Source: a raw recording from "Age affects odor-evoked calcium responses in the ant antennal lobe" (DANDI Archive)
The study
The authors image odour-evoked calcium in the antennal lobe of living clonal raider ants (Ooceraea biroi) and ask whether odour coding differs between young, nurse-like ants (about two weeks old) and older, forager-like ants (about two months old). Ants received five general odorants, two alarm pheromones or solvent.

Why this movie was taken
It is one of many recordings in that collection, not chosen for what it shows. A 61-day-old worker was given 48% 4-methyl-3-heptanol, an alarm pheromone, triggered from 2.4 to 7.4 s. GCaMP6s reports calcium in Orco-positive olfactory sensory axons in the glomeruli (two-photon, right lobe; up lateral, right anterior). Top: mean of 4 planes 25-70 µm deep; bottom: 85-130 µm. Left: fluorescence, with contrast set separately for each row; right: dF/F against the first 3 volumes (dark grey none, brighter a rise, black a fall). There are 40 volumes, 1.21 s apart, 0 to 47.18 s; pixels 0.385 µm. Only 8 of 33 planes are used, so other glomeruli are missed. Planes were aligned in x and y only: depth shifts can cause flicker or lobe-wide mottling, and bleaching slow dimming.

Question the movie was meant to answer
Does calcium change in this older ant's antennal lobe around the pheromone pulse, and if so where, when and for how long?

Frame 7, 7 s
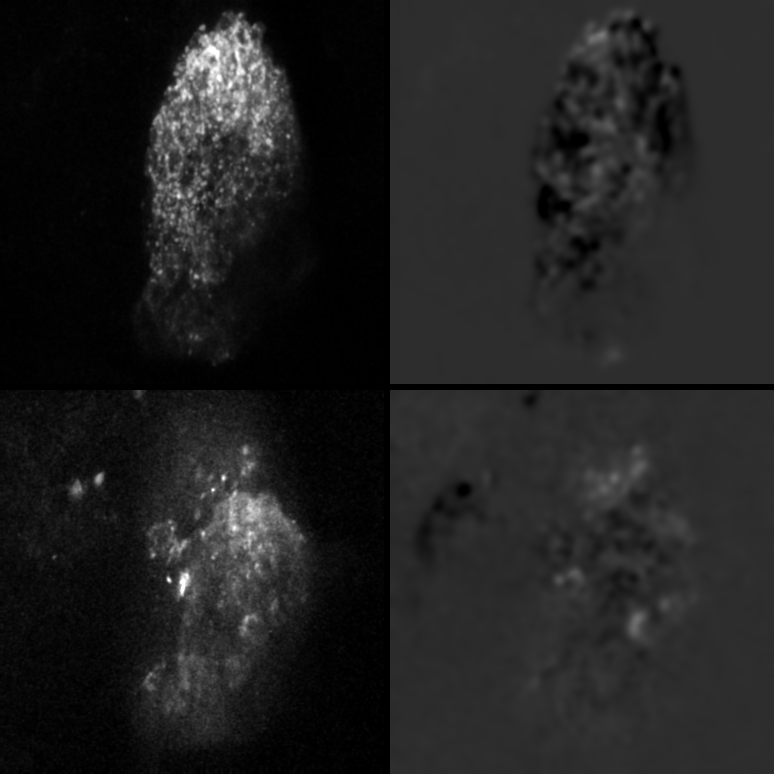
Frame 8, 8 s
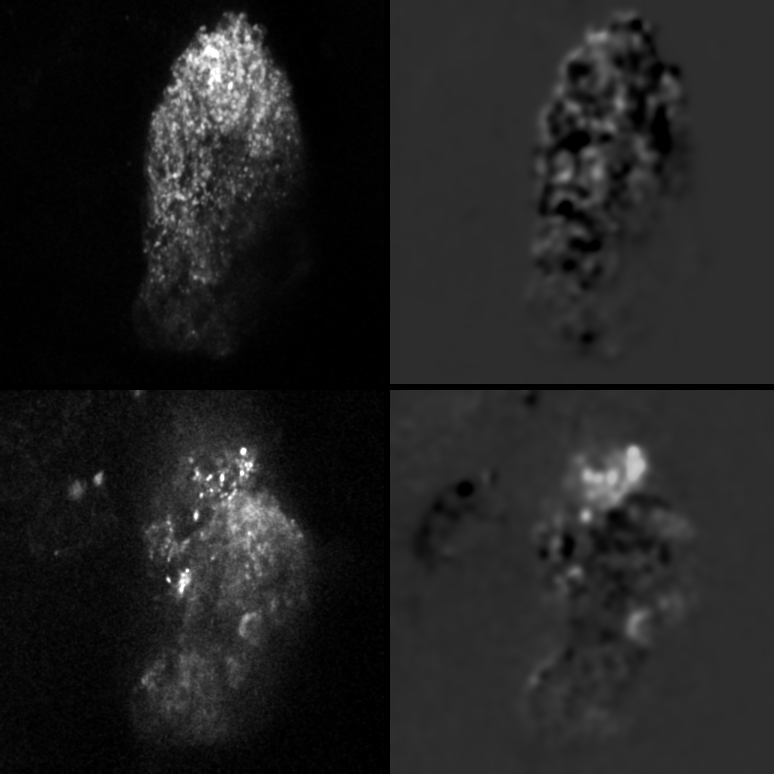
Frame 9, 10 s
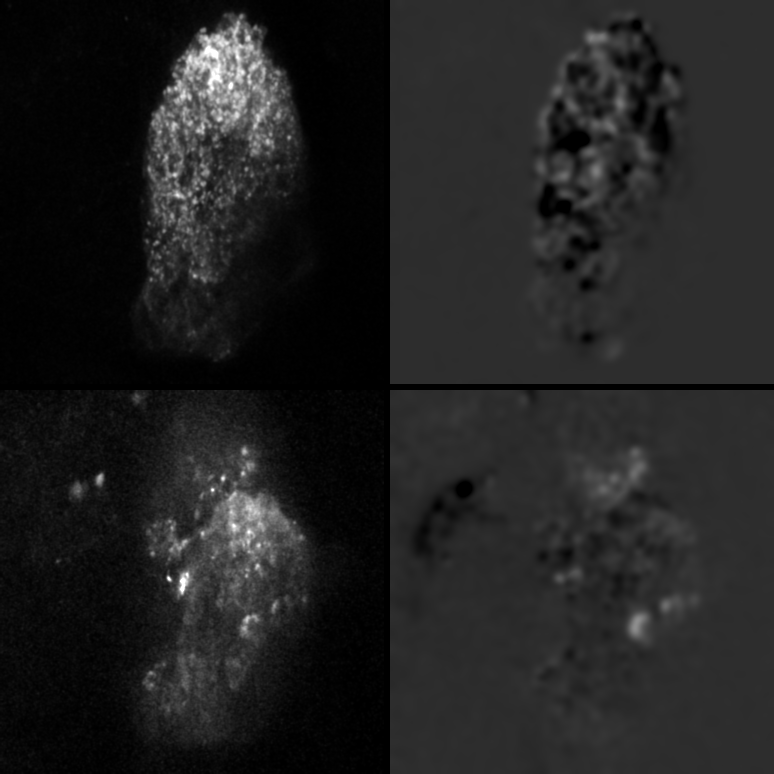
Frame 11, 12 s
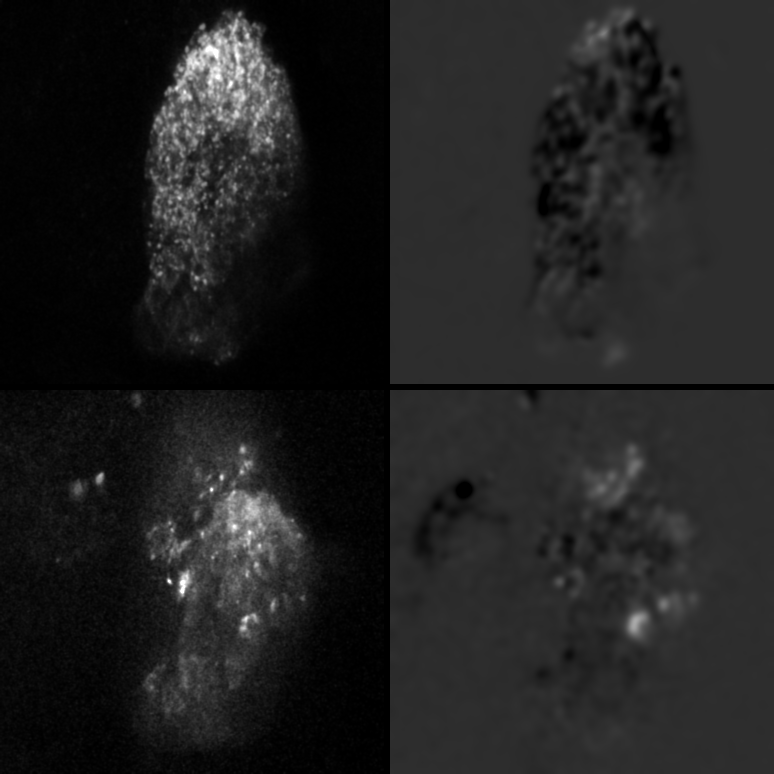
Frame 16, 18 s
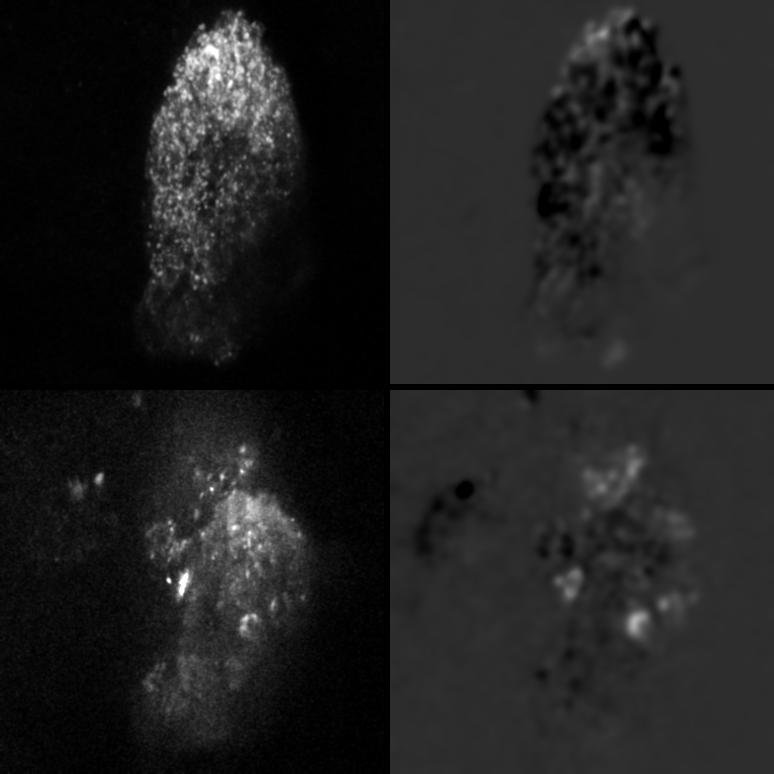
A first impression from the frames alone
One deep glomerulus-sized arc has a slow calcium-like time course that far outlasts the 5 s pheromone pulse. Seen: the arc is barely above baseline at about 5 s, clear by 6-7 s and still climbing after the pulse ends. It stays near its highest from about 13 to 24 s, falls to about half by 31 s and is a faint crescent at 47 s. It kept most of its rise at 16-17 s, when the terminals lateral to the cap came nearest to baseline, and its fall began before the 28-30 s lateral surge. Established: GCaMP6s alone usually decays within a few seconds. Inference: the sensory axons probably kept firing, through lingering odour, slow receptor shut-off or weak adaptation. A response this prolonged to an alarm cue could hold the input on after the source has gone. Limits: a second recording of this pheromone from the same ant, at a different depth, shows no arc, and no solvent recording was compared.

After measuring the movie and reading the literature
Slow alarm-odour response, shared and not odour-specific
A small spot in an ant's smell centre really does stay bright for tens of seconds after a five-second puff of alarm pheromone, but other spots, other ants and even another odour show similarly slow signals, so lingering odour or brain drift could explain the length.

What is missing comes first. There was no solvent recording, no odour trace and no full-depth stack, so the cause of the slow signal cannot be settled here.

What is seen is solid. After a five-second puff of the alarm pheromone 4-methyl-3-heptanol, a C-shaped rim of sensory terminals brightens in raw fluorescence. It starts near 4.8 s, is half risen at 8.5 s, stays above 90% of maximum from 13 to 25 s and halves at about 45 s, later than the first reader judged. Its shape holds and its surround stays flat early. Because the panel averages four widely spaced planes and the brain drifts in depth, the exact decay is insecure: lobe-wide components fit 66% of its variance.

The arc is not special. Two neighbouring spots share its course. I then picked patches by one rule in all six movies. In the four pheromone recordings, from three ants, 22 of 24 patches took until 24 s or later to halve, though some of these, especially lateral ones, are probably moved by drift. In the same ant's repeat, which the first reader took as showing no arc, weak slow peaks of about 0.55 appear at both the arc and its neighbour once the measured shift is applied. That supports a real response.

Two results cut against a special pheromone signal. In the same ant, all 6 propionic acid patches were also slow, several peaking at 25-28 s, although the arc itself did not respond. Ethanol patches, in one young ant, were shorter (0 of 4 lasting to 24 s), but subtracting the lobe median lengthened them to 24-36 s. Age, animal, odour and glomerulus all differ in that comparison.

My leading explanation, at about 45% and by inference, is odour lingering in the delivery path or at the antenna. Tubing is known to prolong low-volatility odours, and earlier sustained pheromone responses in moths were put down to it, although some long activity survived a cleaner device. Slow receptor shut-off or weak adaptation is next, at about 30%; fly sensory axons can show prolonged calcium after near-square pulses. Drift as the main source of the length is about 15%.

The source paper describes six alarm-responsive glomeruli and, by its captions, plots their time series to this stimulus; its peak window falls after the pulse. The text I read does not discuss response duration, and the earlier imaging study could not be opened. What remains new is little more than measured half-decays. An odour trace at the antenna, a solvent trial and depth registration would decide it.

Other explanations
1. Slow receptor shut-off, weak adaptation or sustained axonal calcium (about 30%, may coexist). For: Drosophila ORN axons show prolonged odour-specific calcium with near-square pulses; ethanol patches were briefer. Against: not separable without an odour trace; ethanol came from another, younger ant and other glomeruli, and after subtracting the lobe median its half-decays lengthened from 17-23 s to 24-36 s.
2. Depth drift as the main source of the apparent length (about 15%), or of the whole arc (a few percent of that). For: structure loss, 66% of variance fitted by lobe components, slow patches also under propionic acid, many peaking late at 25-28 s. Against: rise timed to the pulse, flat surround, stable shape, weak recurrence at the same two sites in the repeat, and no arc in the propionic trial (local match r = 0.85; mean 10-24 s dF/F -0.13; a late rise to 0.18 only).
3. Air puff, mechanical or solvent effect (about 6%). Against: arc site did not rise with propionic acid (1 of 1 recording). No solvent movie.
4. Indicator kinetics or saturation (about 4%). Against: main ethanol patch halves by 19-21 s in raw intensity with the same indicator; no saturated pixels.

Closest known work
Nearest: PMC11265976 (opened): same data and stimulus; averaged time series apparently plotted, duration not discussed in passages read. Left as new: only measured half-decays in these recordings.
PMC11449909 (opened, passages): moth and fly pheromone ORNs; tubing adsorption prolongs the stimulus, earlier sustained responses called a delivery artefact, yet some activity lasting over 15 min survived the improved device. Same question; other species, electrophysiology, controlled pulses.
PMC5960692 (opened, passages): Drosophila ORN axons, prolonged odour-specific calcium after 10 s pulses; most positive responses back to baseline within 20 s. Same kind, shorter.
PMC2841603 (opened, passages): Camponotus projection neurons, return over several seconds after 1 s odours, some prolonged tonic components. Ant, but output neurons and shorter.
PMC9941220 (opened, passages): identifies 4-methyl-3-heptanol as alarm pheromone; behaviour and antennal recording, no glomeruli.
Reference 18, the earlier ant imaging study, could not be opened (a check tried an id from memory), so not checked.

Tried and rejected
Contrast scaling: arc seen in raw fluorescence. Saturation: none. x-y drift: about 4 px, shape stable. Repeated frames: none. Baseline choice: adding frame 4 gives peak 1.12. Averaging: the panel averages 4 planes 15 µm apart, so it can mix or miss glomeruli and cannot exclude drift in depth; it cannot by itself produce a pulse-timed rise. Selection bias: pheromone and ethanol ROIs were first picked with different windows, so I repeated it with one rule and both windows in all 6 movies; ethanol stayed shorter in raw intensity, but the gap shrank after detrending. Uniqueness of the arc: rejected. 'No arc in the repeat': rejected as stated; automatic peaks at (221,627) and (251,613), shifted by the measured +23, -3 px, land within about 3 and 6 px of the arc and its neighbour. Pheromone-specific slowness: not supported, given propionic acid. Exponential fits: not used, since tau ranged from 18 to 97 s with model and ROI. A check failed on an import.

